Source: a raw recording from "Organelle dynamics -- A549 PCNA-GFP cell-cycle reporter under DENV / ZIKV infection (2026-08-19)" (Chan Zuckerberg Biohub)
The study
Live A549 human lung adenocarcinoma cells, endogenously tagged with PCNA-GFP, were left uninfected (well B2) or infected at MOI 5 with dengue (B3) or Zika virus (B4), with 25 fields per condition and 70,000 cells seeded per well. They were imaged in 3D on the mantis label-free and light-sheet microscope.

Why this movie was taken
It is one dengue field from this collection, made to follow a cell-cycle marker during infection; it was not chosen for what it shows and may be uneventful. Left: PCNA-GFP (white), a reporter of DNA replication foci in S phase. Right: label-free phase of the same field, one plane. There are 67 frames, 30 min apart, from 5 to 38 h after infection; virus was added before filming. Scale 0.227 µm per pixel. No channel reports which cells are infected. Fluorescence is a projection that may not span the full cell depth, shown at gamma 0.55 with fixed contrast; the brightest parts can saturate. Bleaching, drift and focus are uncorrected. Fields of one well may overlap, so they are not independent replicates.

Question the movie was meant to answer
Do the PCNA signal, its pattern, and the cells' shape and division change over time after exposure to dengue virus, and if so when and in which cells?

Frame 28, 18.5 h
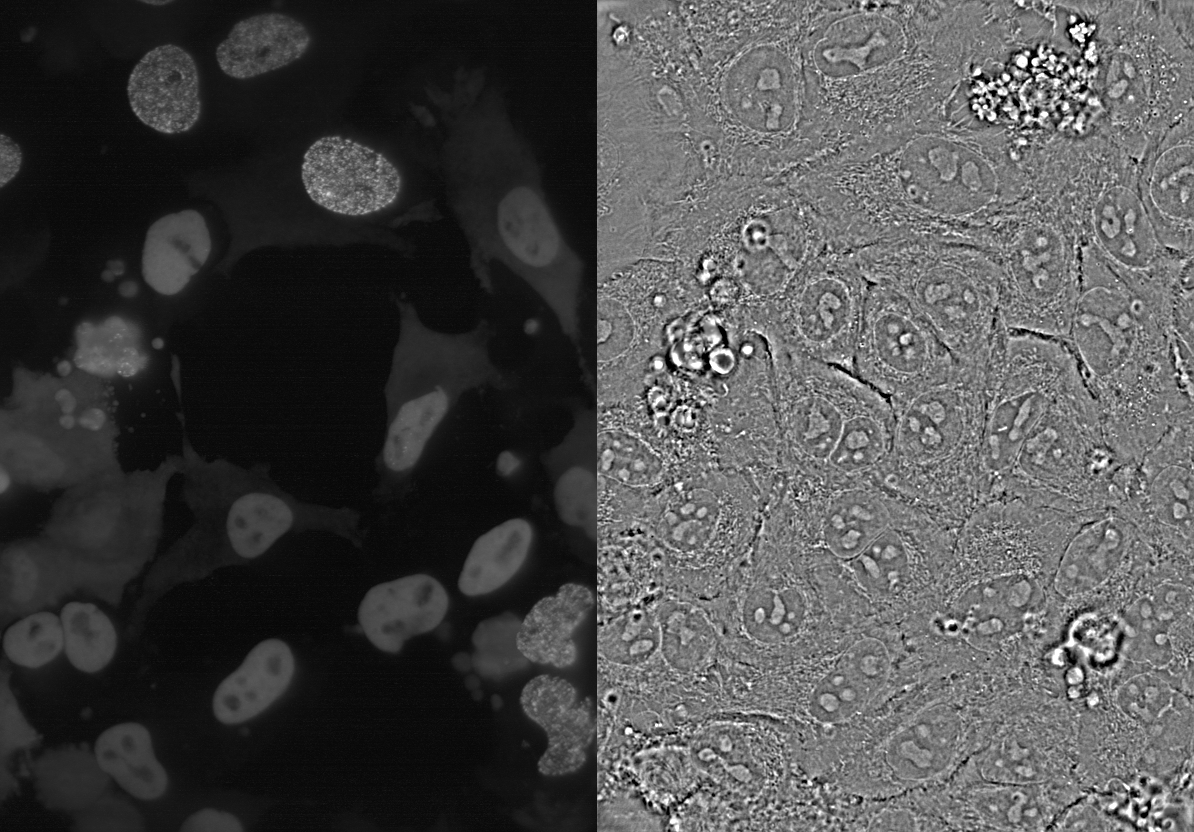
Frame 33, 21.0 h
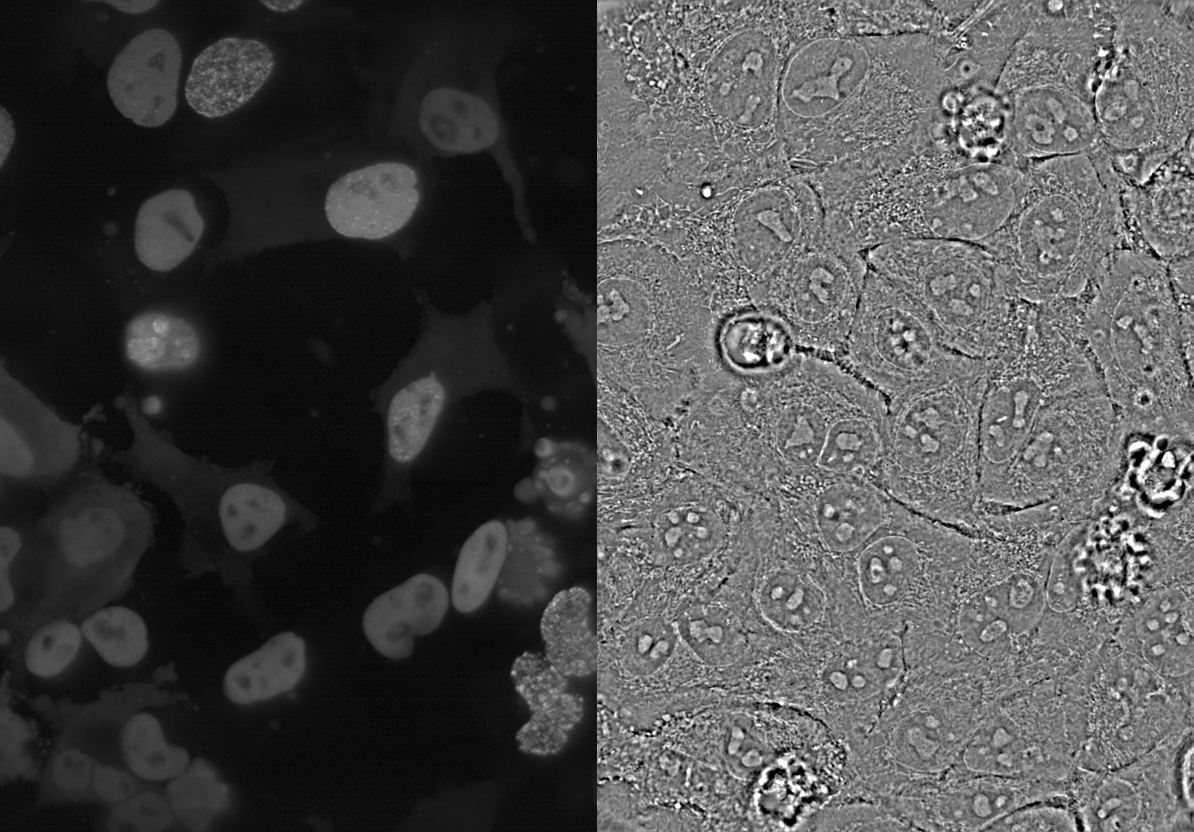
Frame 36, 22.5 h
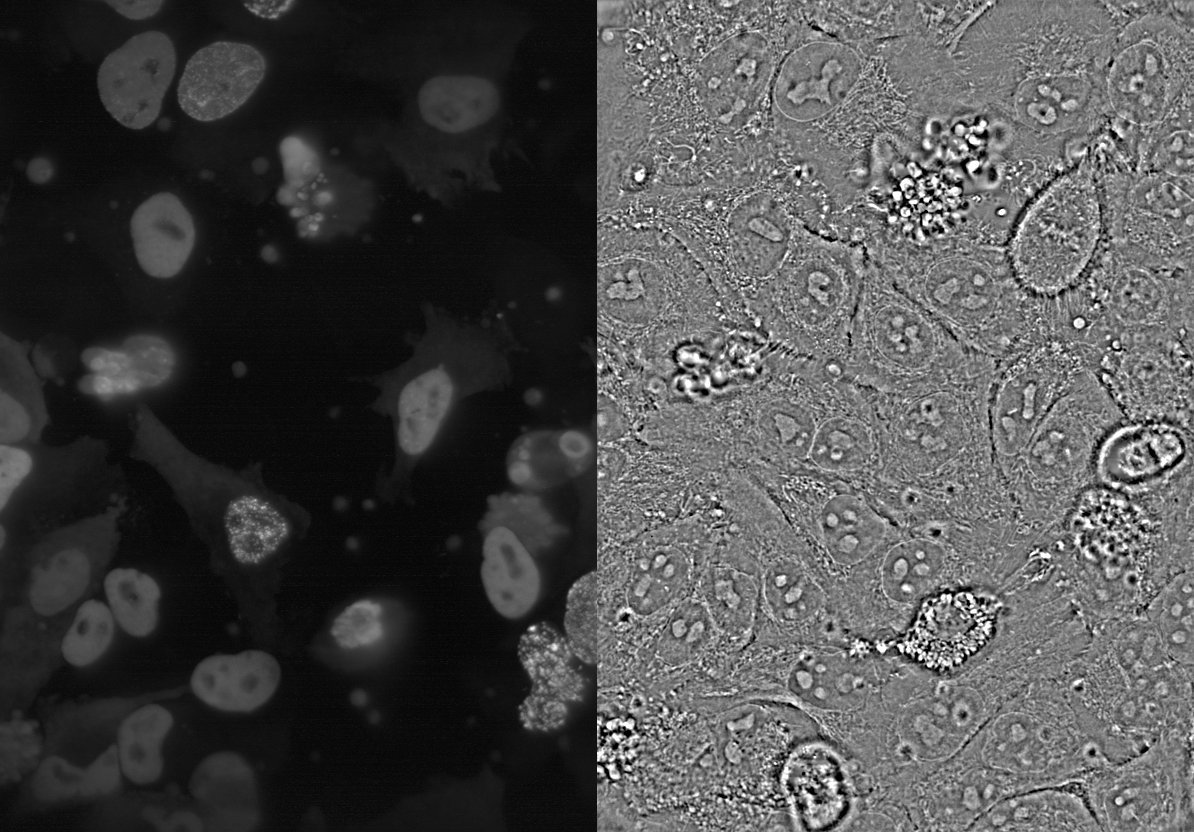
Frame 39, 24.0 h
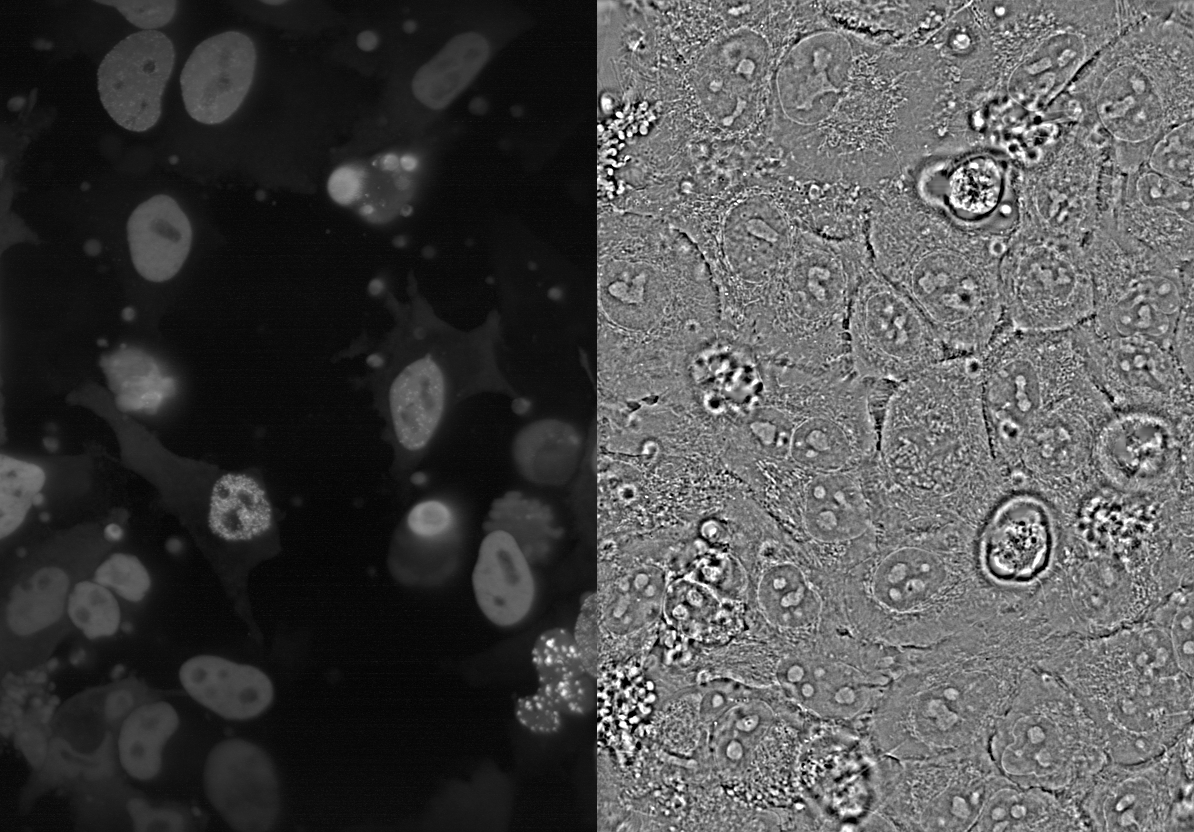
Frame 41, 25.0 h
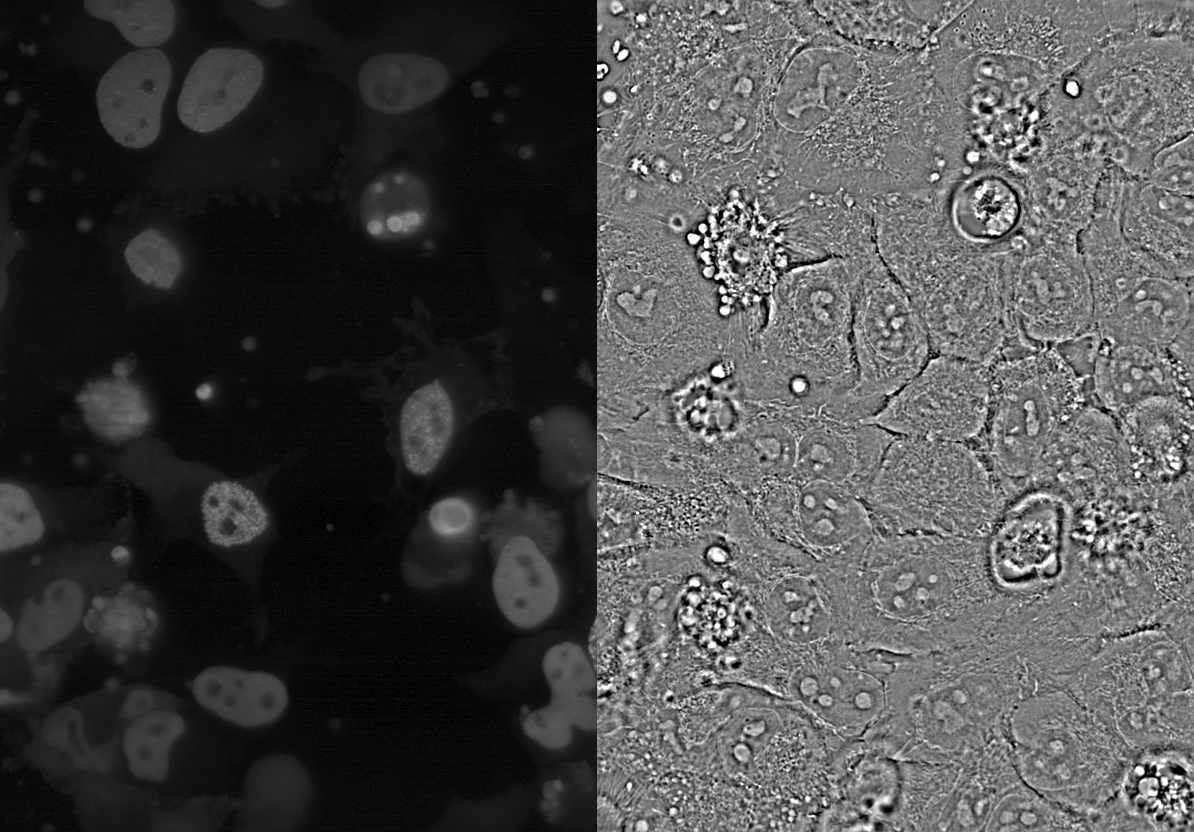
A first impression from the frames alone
S phase ends without the late-replication stage, and every cell that does this dies undivided. Seen: early in the film nuclei gather PCNA into large sparse clusters before the foci clear (6.5, 10.0, 14.5 h). After about 18 h four nuclei go from fine or medium foci straight to a smooth pool (two near 20.5 h, then 23.0 and 34.0 h), and all four later bleb without a visible mitosis. The notes record that uninfected exits all sharpened first, while 13 of 20 dengue exits after 18 h did not. Inference: late-replicating chromatin may be left uncopied, through loss of origin firing, clamp unloading, or failing supply of short-lived replication factors when the cell or virus limits translation. The budded nucleus in the same field exits normally at 24.5 h and divides, so the defect is cell-specific and could mark infected or most stressed cells.

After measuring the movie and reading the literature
DNA copying breaks off early in dengue-exposed cells
In one well given dengue virus, 13 of 24 nuclei that stopped showing a DNA-copying marker after 18 hours did so without the usual final pattern, and none was seen to divide, while none of 15 nuclei in the uninfected well did this; whether the virus or simply approaching death is the cause was not tested.

What the claim needs and lacks comes first. Nobody measured DNA synthesis, DNA content or viral antigen in these cells, and there is one well per condition and no non-viral death control. The cause is therefore untested.

A nucleus copying its DNA shows PCNA as many fine foci, which in the last hours gather into large sparse clusters and then vanish. The first reader saw four dengue-exposed nuclei lose foci without that stage and then die. The pixels confirm 4 of 4: losses at 20.0, 20.5, 23.0 and about 34 h, each followed by blebbing without mitosis. A budded nucleus in the same field clusters, clears at 24.5 h and divides.

Across three dengue fields, 13 of 24 nuclei losing foci after 18 h skipped the clusters, against 0 of 15 in two uninfected fields. One Zika nucleus did so too. Of the 13, ten died, two were intact when last seen, one left the frame and none was seen dividing; six of ten late sharp exits divided. So "every cell dies" holds in the main movie only.

The reader took this as S phase ending without its late stage. Timing suggests S phase was cut short: 3.5-11 h from entry to loss in seven strict nuclei, against 13-21.5 h in eleven uninfected. Two of the seven were under 5 h into S, far from any late stage; five were at 9-11 h, which the reader's version could also fit. Foci came back after complete loss in 2 of 74 dengue tracks and 0 of 32 uninfected, too few to differ statistically. One return is clear: smooth at 23.0 h, full foci by 24.0 h, lost again at 28 h, then blebbing. That cell had not finished S.

Could the imaging have made this? Neighbours keep foci in the same frames, nucleoli stay visible and sharp exits occur as late as 37.5 h, so bleaching and field focus fail. Clipping would lower, not raise, the cluster peaks. One nucleus leaving the projected depth cannot be fully excluded.

That synthesis stops is inferred from hydroxyurea work, the nearest paper opened. Translational stress is a possible trigger: DENV4 raises it in A549 after 12 h, and it cuts DNA synthesis in U2OS. The strongest rival is a general early step of dying. Two Zika nuclei that died with clusters in place weaken it, but controls had no comparable deaths.

New, as far as ten searches show, is the live timing and fate of premature foci loss in a dengue-exposed well. EdU, viral antigen and p-eIF2a on the same filmed cells, with a non-viral death control, would decide.

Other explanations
1. General early step of dying, not virus-specific (35%). For: 10 of 13 die after loss. Against: 2 of 13 stay intact for about 7-10 h; 1-2 nuclei regain foci; 2 Zika nuclei (trk7, trk50) die with late clusters in place. Controls offered no comparable S-phase deaths, so this is not excluded.
2. Selective failure of late replication, the reader's version (15%). For: 5 of 7 timed strict losses come at 9-11 h. Against: 2 of 7 at 3.5-4.5 h, and the return of foci.
3. Completed S phase with clusters missed between frames (under 5%). Clusters span several frames in the controls scored, and entry-to-loss is too short.
4. Focus, bleaching, saturation or projection (5%): neighbours keep foci in the same frames and nucleoli stay visible, but a single nucleus rising out of the projected depth cannot be fully excluded without the z-stack.
5. Well effect or light damage (about 10-15%): same light in controls gives no case, but one well each.
6. DNA damage or p53/p21 displacing PCNA: compatible with the above, untested.

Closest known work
Nearest: PMC11765805 (opened). Live PCNA foci dissociate within minutes under hydroxyurea and return on release. Same readout; drug, no virus, and cells recover. Left as new: premature foci loss in a dengue-exposed well, timed from S entry and followed to fate.
PMC7366693 (opened): integrated stress response or cycloheximide cuts fork progression and EdU within 1 h, reversibly; U2OS, no virus. It cites histone shortage as delaying PCNA removal, which speaks against a histone-only route.
PMC10653888 (opened): DENV4 and Zika raise p-eIF2a in A549 after 12 h, peak 24 h; translation arrest with DENV4 only; DNA replication not in the passages read.
PMC12197577 (opened by keyword): review of live imaging of Flaviviridae; no match for cell cycle, PCNA, FUCCI or S phase.
PMC9937006 (abstract only): coronavirus proteins bind polymerase delta and arrest S phase; another virus, not live.
PMC9093132 (abstract only): Zika causes unscheduled mitosis with DNA damage in neural progenitors; no mitosis seen here.
PMC3447815 (abstract only): normal early, mid and late PCNA patterns.

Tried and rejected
Against my reading or narrowing it:
- Reversal is rare: 2 of 74 dengue tracks, one touching the frame edge; 2 of 4 automatic dengue hits were debris. Main trk60 only dims and partly returns (0.16, 0.08, 0.12). B_3_0020 trk32 and trk35 show a one-frame return by eye only.
- B_3_0085 trk14 and B_3_0020 trk13 keep faint foci after "loss", and trk70 is micronucleated; all three are left out of the strict count.
- Some dengue-well nuclei do neither: B_3_0085 trk32 keeps foci for at least 20 h to the end.
- A control nucleus (B_2_0006 trk43, 20 h) dropped below the index threshold although foci stay visible in the strip, so the threshold alone is not enough.
- Smooth loss also occurs before 18 h (trk45 13.5 h; trk17 and trk35 17.5 h); main trk7 fades before dying at 17 h.
- "Every cell that does this dies" fails across fields (trk55, trk94). Sharp exit does not guarantee division (trk16, trk50 die; trk47 stays undivided; main trk17 not seen to divide in about 12 h).
- Main trk13 fades slowly from 0.12, so its loss is less abrupt than the other three.
- First exit detector missed lobed and edge nuclei; replaced. No field-wide collapse that would suggest focus loss. PCNA total and nuclear area judged too indirect for DNA content.

